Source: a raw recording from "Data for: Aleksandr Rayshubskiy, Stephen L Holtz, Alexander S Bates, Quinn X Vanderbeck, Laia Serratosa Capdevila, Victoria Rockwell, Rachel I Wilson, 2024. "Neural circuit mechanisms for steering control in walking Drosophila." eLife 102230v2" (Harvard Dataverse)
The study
The authors examine circuits for steering in walking Drosophila. This collection holds 177 two-photon trials of the central complex from four experimental and four control flies. Pump puffs (presumably ATP) were apparently meant to activate P-EN1 neurons through the channel P2X2 while E-PG compass neurons were imaged.

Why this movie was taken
It is one control trial of many, not chosen for its content. From labels, the fly is inferred to carry GCaMP6f in E-PG neurons (60D05) and P2X2 without a P-EN1 driver, and to be tethered on a ball. Top: green, inferred GCaMP6f; magenta, red detector, source unknown. Bottom: green dF/F of the same field, black-red-yellow-white, 0 to 1.7; F is each pixel's 20th percentile. 250 frames, 0.2421 s each, 0 to 60.5 s. Inferred puffs at 1.7, 11.2, 17.1, 23.1, 31.9, 36.7, 41.9, 48.1, 54.7 and 57.9 s. Each frame averages 3 volumes of 16 planes (nominal step 6 µm), so depths overlap; smoothed, no motion correction, so brain movement can change dF/F. Neuropil, orientation and scale are not given; walking is not shown.

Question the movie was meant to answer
In a control fly, where is the green signal over time, and does it change in any consistent way around the puffs?

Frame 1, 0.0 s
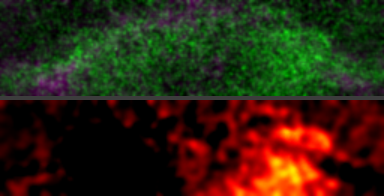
The E-PG neurons are the fly's compass cells. In other work, their dendrites tile the ellipsoid body and their axons reach the protocerebral bridge and gall [PMC5440168]. Recurrent excitation and broad inhibition hold one local bump of activity, which tracks heading. P-EN neurons shift that bump when the fly turns: those from the two halves of the bridge project back to the ellipsoid body with opposite offsets, so unequal extra drive to P-EN1 cells should push E-PG activity around the ring. Here P2X2 is inferred to have no P-EN1 driver, so ATP puffs should not directly excite those cells. The trial therefore asks what the compass does by itself, or in response to the puff's pressure or other non-specific effects.

Before the first inferred puff, the E-PG population already has a concentrated calcium signal. GCaMP fluorescence outlines a broad arch of neuropil, but dF/F is high mainly in one flank, reaching roughly 1. The opposite flank contains labelled processes yet sits near its own baseline, so those processes are probably quiet rather than absent. This asymmetry fits a compass bump, though overlapping depths and an unidentified neuropil prevent assigning it a heading, and one frame cannot show whether it is stable.

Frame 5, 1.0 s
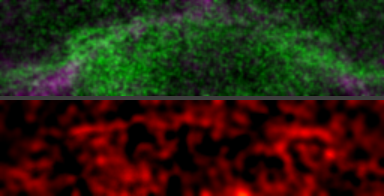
The E-PG activity leaves its initial flank within about a second, and because this precedes the first inferred puff at 1.7 s, the puff cannot be the cause. The calcium signal there does not simply fade. At 0.2 to 0.5 s its deeper part shifts toward the midline along the cropped edge, while a narrow strip at the outer margin briefly strengthens; both then fall, to roughly 0.5 or less by 1.0 s. Meanwhile the opposite flank climbs from baseline to a weak, diffuse signal, and its raw GCaMP fluorescence becomes the brighter of the two.

This fits a bump moving between E-PG subsets, probably as the fly turns and its own P-EN cells shift the excitation while inhibition silences the former site. Some of the path may lie outside the field. A general drop in activity is also possible, and slight brain movement could exaggerate the narrow strip. Without walking data, a turn remains a guess.

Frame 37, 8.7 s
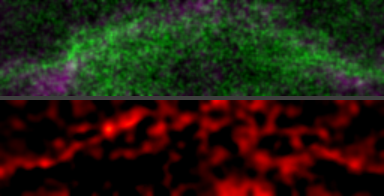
The E-PG population does not fall silent at once: the rise beside the larger red-detector patch condenses into a weak patch before fading. Its calcium reaches roughly 0.6 by 1.7 s, dips at 2.2 s, returns at 2.4 to 2.7 s and is gone by 3.4 s. This fits a weak bump that had moved to that flank. It was already there before the 1.7 s puff and does not clearly strengthen or change flank afterward, so the puff evokes no obvious response, as expected without the P-EN1 driver.

From about 3.4 to 7 s the deep neuropil on both flanks is near baseline, so the bump has probably weakened further or lies beyond the cropped field. By 7.0 to 7.5 s weak activity returns on the originally active flank and peaks near 0.7 at 7.7 s, long after the puff. At 8.7 s a patch of roughly 0.5 persists at the cropped edge near the midline, perhaps the margin of a bump passing out of view.

Thin bands along both outer margins, clearest from 4.9 s, come with a slight shift of both labelled tracts toward the crest side and little gain in total tract fluorescence, so they probably reflect brain displacement.

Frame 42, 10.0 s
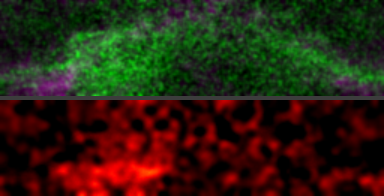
The E-PG population has regained a concentrated patch of activity, but in the deeper neuropil of the flank that was silent at 8.7 s, beside the larger red-detector patch. The patch near the midline breaks up by about 9.2 s, leaving only scattered weak signal. At 9.5 s a small spot of about 0.5 appears at the cropped edge on the other side of the midline; calcium then begins to rise in that flank at 9.7 s and spreads along the edge by 10.0 s, to roughly 0.6 to 0.8. Raw GCaMP fluorescence brightens broadly in the same place while the arch keeps its outline, so calcium entry explains this better than sideways brain movement, though a depth shift is possible.

This order suggests a weak bump crossing the midline through deep neuropil, with part of its path outside the field. The rise comes about eight seconds after the first puff and before the second, so neither is a likely trigger. Probably the compass's own inputs shifted the bump, perhaps during a turn. Local re-formation after a weak period is also possible.

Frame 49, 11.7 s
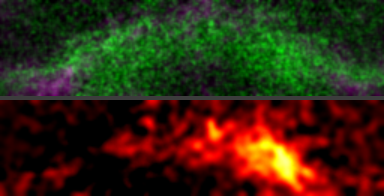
The E-PG population moves its activity from one flank to the other, and a strong bump forms where calcium was high at the start. The patch beside the larger red-detector patch peaks near 10.2 s, persists at 10.7 s and is gone by 11.2 s. A weak spot then appears at the arch's crest; by 11.4 s it is stronger and a second patch has lit in the opposite flank. By 11.7 s that flank dominates at roughly 1.3 to 1.5, with matching raw GCaMP brightening, while the crest lingers. The bump may have swept over the crest, or one site may have been silenced as another ignited.

The rise follows the inferred 11.2 s puff within about half a second, but the first puff evoked nothing similar and the old patch was already gone in the frame at puff time. A turn by the fly is a plausible cause; a startle to the puff, or leaky P2X2 expression, cannot be excluded. Slight brain displacement may add to the crest signal, but probably does not explain so large a flank rise.

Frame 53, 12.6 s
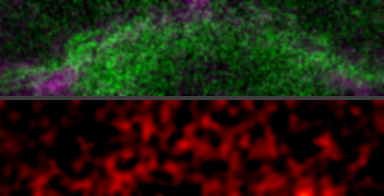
The strong E-PG bump is short-lived: its calcium collapses within about a second of its peak, so the compass does not hold this position. Activity in the flank falls from roughly 1.4 to 0.8 or 0.9 by 11.9 s, pauses near that level at 12.1 s, then drops to weak scattered signal by 12.4 to 12.6 s. The crest stays moderately active until 12.1 s, then fades too. Such a fall is compatible with GCaMP6f decay after firing drops sharply, probably through inhibition or a shift in excitation.

As it fades, the remaining activity lies deeper in the flank, and at 12.6 s a small patch of about 0.6 remains at the cropped edge. The bump may therefore be leaving the field rather than dying out. The opposite flank shows only a weak, diffuse rise, too faint to call a new bump. A transient this brief after the 11.2 s puff could fit a startle or a spontaneous turn; later puffs must show whether it recurs.

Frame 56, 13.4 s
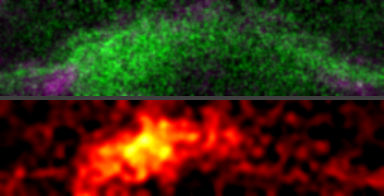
The E-PG population forms a strong bump again, now in the flank beside the larger red-detector patch. The small patch at the cropped edge of the opposite flank is gone by 12.9 s, when the visible neuropil is almost quiet. Calcium then rises quickly: at 13.1 s a band of roughly 0.6 to 0.8 spans the flank's middle and reaches toward the crest, while the deepest edge stays near baseline; by 13.4 s the middle reaches about 1.2 to 1.4, with weaker activity over the crest. Raw GCaMP brightens there while the arch and red-detector patches hardly shift, so brain movement is an unlikely cause.

Activity has now alternated between flanks over about three seconds. Because the middle and crest light before the deep edge, the bump more probably came back over the crest, or re-formed locally, than circled through the unseen part of the neuropil. A jump between sites remains possible. At about 2 s after the 11.2 s puff, this rise is too late to be a simple, direct ATP response, though a turn begun by the puff could still be involved.

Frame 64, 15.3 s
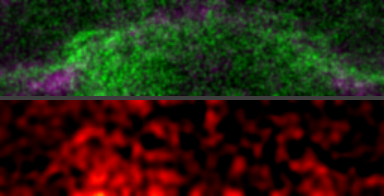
The E-PG population strengthens its bump in the same flank for less than a second, then moves it deeper as it fades. From 13.4 to 14.1 s, calcium climbs past the 1.7 display limit in the part of the flank nearest the crest, and the adjoining crest stays active too, falling only from 14.3 s. The active zone does not clearly narrow during the climb. Recurrent excitation could raise the peak this way without a change of heading.

By 14.3 s the flank has dropped to roughly 0.8 to 1, most steeply near the crest, while the deep edge stays near 0.5 until 15.0 s; only weak signal remains by 15.3 s. The activity's centre thus slides from beside the crest to the cropped edge, which fits a bump continuing around the neuropil and leaving the field better than one fading in place. The red-detector patches stay still, so sideways brain movement is an unlikely cause.

The labelled tracts on both sides brighten and dim with the bump. Their total fluorescence rises, so they probably carry calcium in E-PG axons. No puff falls within this interval, so neither the peak nor the collapse has an immediate puff trigger.

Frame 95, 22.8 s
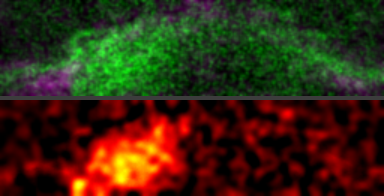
The E-PG population returns twice to the flank beside the larger red-detector patch, with several near-silent seconds between. The residual signal is mostly gone by 16.2 s. At 16.5 s a strip stands out along the outer margin, and from 16.7 s calcium fills the deep part of this flank, strongest at the cropped edge, reaching most of its height before the 17.1 s puff. It holds until about 18.4 s, then falls to traces by 19 s. The bump was probably only partly in view. Because the rise started first, the puff is not its cause, and it does not visibly dislodge the activity. The flank is also the opposite of the one that lit after the 11.2 s puff, which argues against a fixed puff response.

After near-baseline activity at 20.4 and 21.6 s, a much stronger bump occupies the flank's middle and reaches toward the crest at 22.8 s, with matching raw GCaMP brightening. It appears before the 23.1 s puff and over four seconds after the previous one, so the compass can form a strong bump without an immediate puff trigger, probably through its own recurrent excitation and heading inputs.

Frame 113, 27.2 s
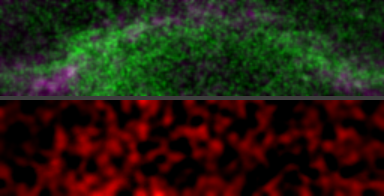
The E-PG population now holds its bump in one place for over three seconds, the longest hold so far, before losing it. Calcium in the flank beside the larger red-detector patch jumps past the display limit by 23.1 s, sags by about 40% at 24.0 s, climbs again by 25.5 to 25.8 s and barely shifts, while the midline and opposite neuropil stay quiet. Recurrent excitation with broad inhibition would allow this if heading input were steady.

The 23.1 s puff falls inside this hold. The bump was already there and near its peak, and it does not move around the arch afterward, as expected without P-EN1 drive.

The labelled tracts on both sides brighten during the hold and dim by 27.2 s. Their total fluorescence rises by roughly a quarter to a half while the red detector shows no unusual steadiness, so this is probably calcium in E-PG axons. In other work, one ellipsoid-body bump feeds both sides of the protocerebral bridge [PMC5440168]. Calcium drops sharply by 26.5 s and is close to baseline by 27.2 s, with no puff nearby and no bump lighting elsewhere in view, so activity either left the field or weakened.

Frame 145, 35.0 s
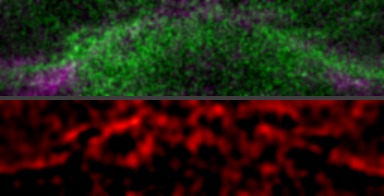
The E-PG population shows no strong bump in view across these eight seconds, the longest such gap so far. GCaMP still outlines the arch, so the cells remain labelled but their visible arbors are near baseline. Activity flickers instead. At 27.5 s a small spot lights at the cropped edge near the midline, and around 29.2 s a patch of roughly 0.6 to 0.7 appears deep in the flank beside the larger red-detector patch for about half a second. Weak, diffuse calcium follows between the crest and that flank at 31.1 s, then deeper in it at 32.3 to 32.7 s, and fades by 33.0 s. The edge spot may be the margin of a bump that has left the field, or the bump may simply be weak.

The 31.9 s puff is followed within half a second only by that faint deep signal and brings no strong rise in either flank, unlike the 11.2 s puff, so a fixed puff response now looks less likely.

At 35.0 s both labelled tracts show thin bands, but here they have shifted slightly toward the crest side without gaining total fluorescence. Unlike the tract signal during the 23 to 26 s hold, this is probably brain displacement, while the deep neuropil stays quiet.

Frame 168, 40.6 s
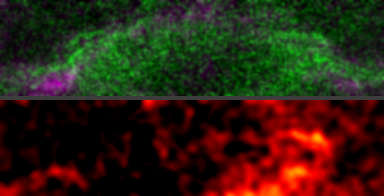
The E-PG population brings activity back into view and ends the interval with a bump in the flank opposite the larger red-detector patch, absent there since about 12 s. Calcium is near baseline at 36.9 s, just after the 36.7 s puff. By 37.9 s, a compact patch of roughly 0.7 lights deep in the flank beside the larger patch. It weakens by 38.2 s, reappears slightly nearer the midline at 39.1 to 39.6 s, and by 40.1 s the opposite flank's deep edge is strongly active, staying near 0.8 to 1 at 40.6 s, while the first flank is mostly dark.

This sequence fits a bump travelling through the deep neuropil, partly beyond the cropped edge, rather than over the crest; a jump remains possible. The outer band on the active flank's shoulder rises with the deep signal, and fluorescence there grows overall while the neighbouring tract stays in place. It could be activity in superficial arbors of the same cells or a depth change, but sideways displacement explains it poorly.

The strong rise comes over three seconds after the puff. The earlier small patch could follow it, but its place and delay differ from the 11.2 s case, so no consistent response has emerged.

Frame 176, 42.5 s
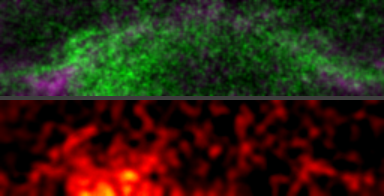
The E-PG population loses its bump in the flank opposite the larger red-detector patch and forms another beside that patch, so activity alternates between flanks again. The first flank stays strong at 40.8 s, but its deep activity is weak by 41.3 s, and its outer shoulder band fades over the same half second or so. Weak activity then moves along the cropped edge toward and across the midline from 41.3 to 42.3 s, with a brief bright spot at 41.8 s below the other flank, and by 42.5 s that flank's deep half reaches about 1 with broad GCaMP brightening. The bump probably travelled through neuropil at or just beyond the edge; the intermediate signal is weak, so a jump remains possible.

The rise follows the 41.9 s puff by about 0.6 s, a delay close to the 11.2 s case but in the opposite flank. The old bump had already gone and the edge activity was already moving before the puff, so the shift was probably under way. A startle-evoked turn could still contribute, but no fixed direction of response is emerging.

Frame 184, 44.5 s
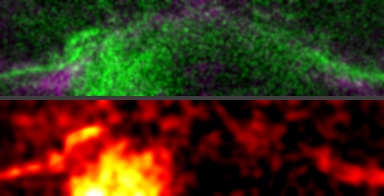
The E-PG population turns the newly arrived activity into a strong, stationary bump and holds it for about two seconds. Calcium in the deep neuropil beside the larger red-detector patch climbs from about 1 to near the display limit by 43.2 s, eases at 43.7 s, then stays strong through 44.5 s. Without continued firing, GCaMP6f should have decayed substantially over this time, so the cells are probably still being driven, with recurrent excitation sustaining them while inhibition keeps the midline and opposite deep neuropil quiet.

The bump reaches the cropped edge, so its true centre may lie outside the field. Both labelled tracts brighten during the hold, as at 23 to 26 s, and their total fluorescence rises, so E-PG axons probably carry the activity out of the neuropil on both sides. The tract beside the bump also shifts slightly late in the hold, so part of the bright shoulder band may be displacement.

This hold outlasts the 41.9 s puff by over two seconds, unlike the brief transient after 11.2 s. Even if the puff prompted a turn, the activity then settles without any further progression around the arch.

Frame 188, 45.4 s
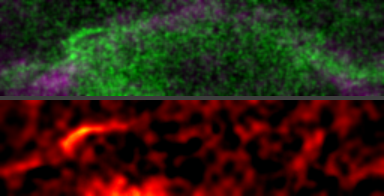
The E-PG population gives up its two-second hold, and the activity drains toward the deep, cropped side of the flank. Calcium is still near the display limit at 44.7 s. By 44.9 s the part nearer the arch has dropped sharply, by 45.2 s only a narrow strong patch remains at the cropped edge, and by 45.4 s a strip of roughly 0.6 to 0.7 is left. This fall is slow enough for GCaMP6f decay after firing drops. Because the deepest part fades last and the arch barely shifts, the bump is probably moving out of view, although uniform weakening or a depth shift could look similar. No bump lights in the opposite flank.

The band along the arch's shoulder fades more slowly than the deep calcium. The adjoining tract has shifted slightly, so part of the band is probably displacement, though superficial E-PG arbors may contribute. Both labelled tracts lose fluorescence as the hold ends, as at 27.2 s, which fits their axons falling quiet with the bump. Perhaps the fly turned, shifting its compass. No puff falls nearby, so this loss has no immediate puff trigger.

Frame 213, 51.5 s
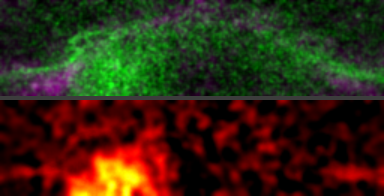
The E-PG population goes over five seconds without a strong bump in view, then rebuilds one in the flank beside the larger red-detector patch. The draining strip is gone by 45.7 s. A patch of roughly 0.7 returns at the cropped edge at about 47 s and weakens slowly through 48.6 s, so the bump may have lingered just outside the field. The 48.1 s puff falls during this weak activity. Half a second later the edge activity is no stronger, and by 49.6 s the flank is at baseline, which again argues against a fixed puff response.

At 50.3 to 50.5 s a small patch of about 0.7 appears at the edge, slightly toward the midline from where the bump forms. Weak edge activity shows just across the midline at 50.8 s, and by 51.5 s the deep flank reaches more than 1, with broad raw GCaMP brightening. This resembles 41.8 to 42.5 s and fits a bump re-entering from unseen neuropil, though local re-ignition is possible. At over three seconds after the puff, a direct ATP effect is unlikely.

The arch's shoulder band is clearest at 50.1 to 50.5 s, with a slight shift of the adjoining tract, so displacement probably contributes; it is weak during the strong bump.

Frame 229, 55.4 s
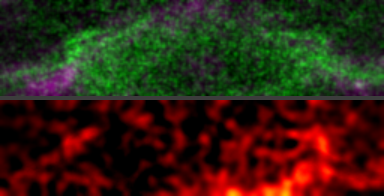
The E-PG population keeps its bump beside the larger red-detector patch for over three seconds, then gives it up as activity appears across the midline. Calcium sags to about 1 at 52.5 s, then climbs past the display limit by 53.5 s without leaving the flank, so these cells are probably being re-excited while inhibition keeps the opposite flank quiet. Both tracts brighten most at this peak, again suggesting that E-PG axons carry the bump's activity.

By 54.7 s the calcium has fallen sharply, with its strongest remnant at the cropped edge, slightly toward the midline. At 55.2 s weak activity spans that edge on both sides of the midline, and by 55.4 s the flank is dark and a band of roughly 0.8 to 1 follows the edge from near the midline into the opposite flank. The quiet crest favours travel through deep neuropil over a path across the arch. The opposite shoulder's thin band rises with this deep activity and may be arbors of the same cells.

The new activity follows the 54.7 s puff by about 0.7 s, resembling the 11.2 s case, but the old bump had been falling for nearly a second by then. A startle-evoked turn could contribute, yet a shift already under way fits better.

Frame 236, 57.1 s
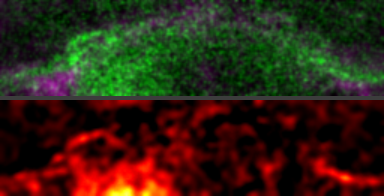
The E-PG population returns its activity to the flank beside the larger red-detector patch, so the excursion across the midline lasted only about a second. At 55.6 s the opposite flank's deep edge is still strong, around 1.1, and by 55.9 s a small bright patch remains there with weaker signal reaching toward the midline. At 56.1 s that side is fading and a patch of about 0.8 lies at the edge just across the midline; by 56.6 s it sits farther into the returning flank, with broad raw GCaMP brightening and dF/F above 1.

This order suggests a bump retracing its path through deep neuropil, as a reversed turn might produce, although the crossing takes only a frame or two and a jump remains possible. Walking flies do make very fast body turns [PMC4205811]. The opposite shoulder's band peaks as deep calcium begins to shrink and is gone with it half a second later, so it follows the bump only loosely, and depth changes may contribute.

The return begins about 1.4 s after the 54.7 s puff and before the next. The brief opposite-flank visit resembles that after 11.2 s, so an occasional startle-evoked turn remains possible, but most puffs lack this sequence.

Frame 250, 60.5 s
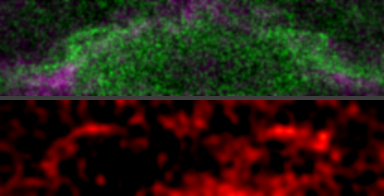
The E-PG population loses its strong bump beside the larger red-detector patch, and the remaining activity drifts along the cropped edge toward the midline. Calcium has already dropped by 57.6 s, before the 57.9 s puff, and the flank is nearly dark at 58.3 s. A narrow patch of roughly 0.8 to 1 then returns at the edge from 58.8 s, sitting slightly nearer the midline by 60.0 s. By 60.5 s that flank is quiet, and a weak, broad band of about 0.5 to 0.6 extends from near the midline into the opposite flank. This probably shows the margin of a bump moving through unseen neuropil, though the last band is faint and the arch changes shape then, so brain displacement may contribute.

The puff triggers no new strong bump. Over the trial, activity rises, holds and switches flanks with no consistent timing or direction after puffs, as expected without P-EN1 drive. Occasional startle-evoked turns remain possible, but walking data would be needed to identify them.

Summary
E-PG neurons form the fly's compass: in other work, recurrent excitation and broad inhibition sustain one local activity bump, and P-EN input shifts it as the fly turns. Here GCaMP outlines a stable arch, while calcium within it is usually concentrated in one place. Activity starts in one flank (0 s), fades by 1 s as a weak patch forms beside the larger red-detector patch, and returns there at 10.0 s. It switches over the crest to the first flank at 11.7 s, is nearly gone by 12.6 s, and forms a brief strong bump beside the patch at 13.4–14.1 s. That flank is partly active at 16.7–18.4 s and holds strong bumps at about 22.8–26.3, 42.5–45.2 and 51.3–54.7 s, while the opposite flank lights only briefly near 40.1–41.1 and 55.4–55.9 s. Quiet gaps separate these episodes, the longest around 27–38 s, broken only by weak flickers. Activity often drains at the cropped edge (45.4 s) or crosses the midline along it (41.3–42.3, 55.2, 56.1 s), so the bump probably travels partly through unseen neuropil. By 60.5 s only a weak band remains near the midline. Turns probably drive these shifts, but walking is not shown.

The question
Largely answered for this trial. Calcium is mostly in the deep neuropil of either flank, more often beside the larger red-detector patch, with little at the crest. It shows no consistent change around the puffs. Strong rises follow those at 11.2, 41.9 and 54.7 s within about 0.7 s, but in different flanks, and the last two shifts were already under way. The puffs at 1.7, 31.9, 36.7, 48.1 and 57.9 s evoke no prompt strong bump, and the rises at 16.7 and 22.8 s precede their puffs. Across the ten puffs, the change in activity pattern is slightly larger than at shifted times, but not beyond chance (8% of shifts do as well). In one experimental fly with P2X2 in P-EN1 neurons, by contrast, all three puffs are followed within about a second by a strong patch in the same place. This fits absent P-EN1 drive here. Ten inferred puffs, a cropped field and no walking data leave small or startle-related effects possible.

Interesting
First, the bump stays for seconds beside the larger red-detector patch but only about a second opposite. Another trial of this fly shows the same bias, whereas a trial of a second control fly is active mostly in the other flank. The fly may prefer a heading, or labelling or cropping may favour one side. I am fairly sure of the pattern and unsure of its cause. Imaging the whole ring with ball tracking, across trials and flies, would test it.

Second, stationary bumps vary in strength, climbing past the display limit by 53.5 s after sagging at 52.5 s. Compass gain may change without a heading change, perhaps with arousal or walking speed; in other work, bump height and width vary with the heading cues available [PMC12321575]. My confidence is moderate, because depth shifts could contribute. A calcium-insensitive reference and walking records would help.

Third, the labelled tracts on both sides brighten with strong bumps beside the larger red-detector patch, gaining about 30–40% in total fluorescence, and dim as they end (27.2, 45.4 s). Red-detector motion is not reduced then, so this is probably calcium in E-PG axons leaving the neuropil on both sides. The same happens in the fly's other trial. My confidence is moderate, because the weaker bumps opposite do not brighten the tracts, and the thin bands at 5–8 and 35 s, which shift without gaining fluorescence, are probably displacement. Imaging the bridge and gall together with this neuropil would test it.

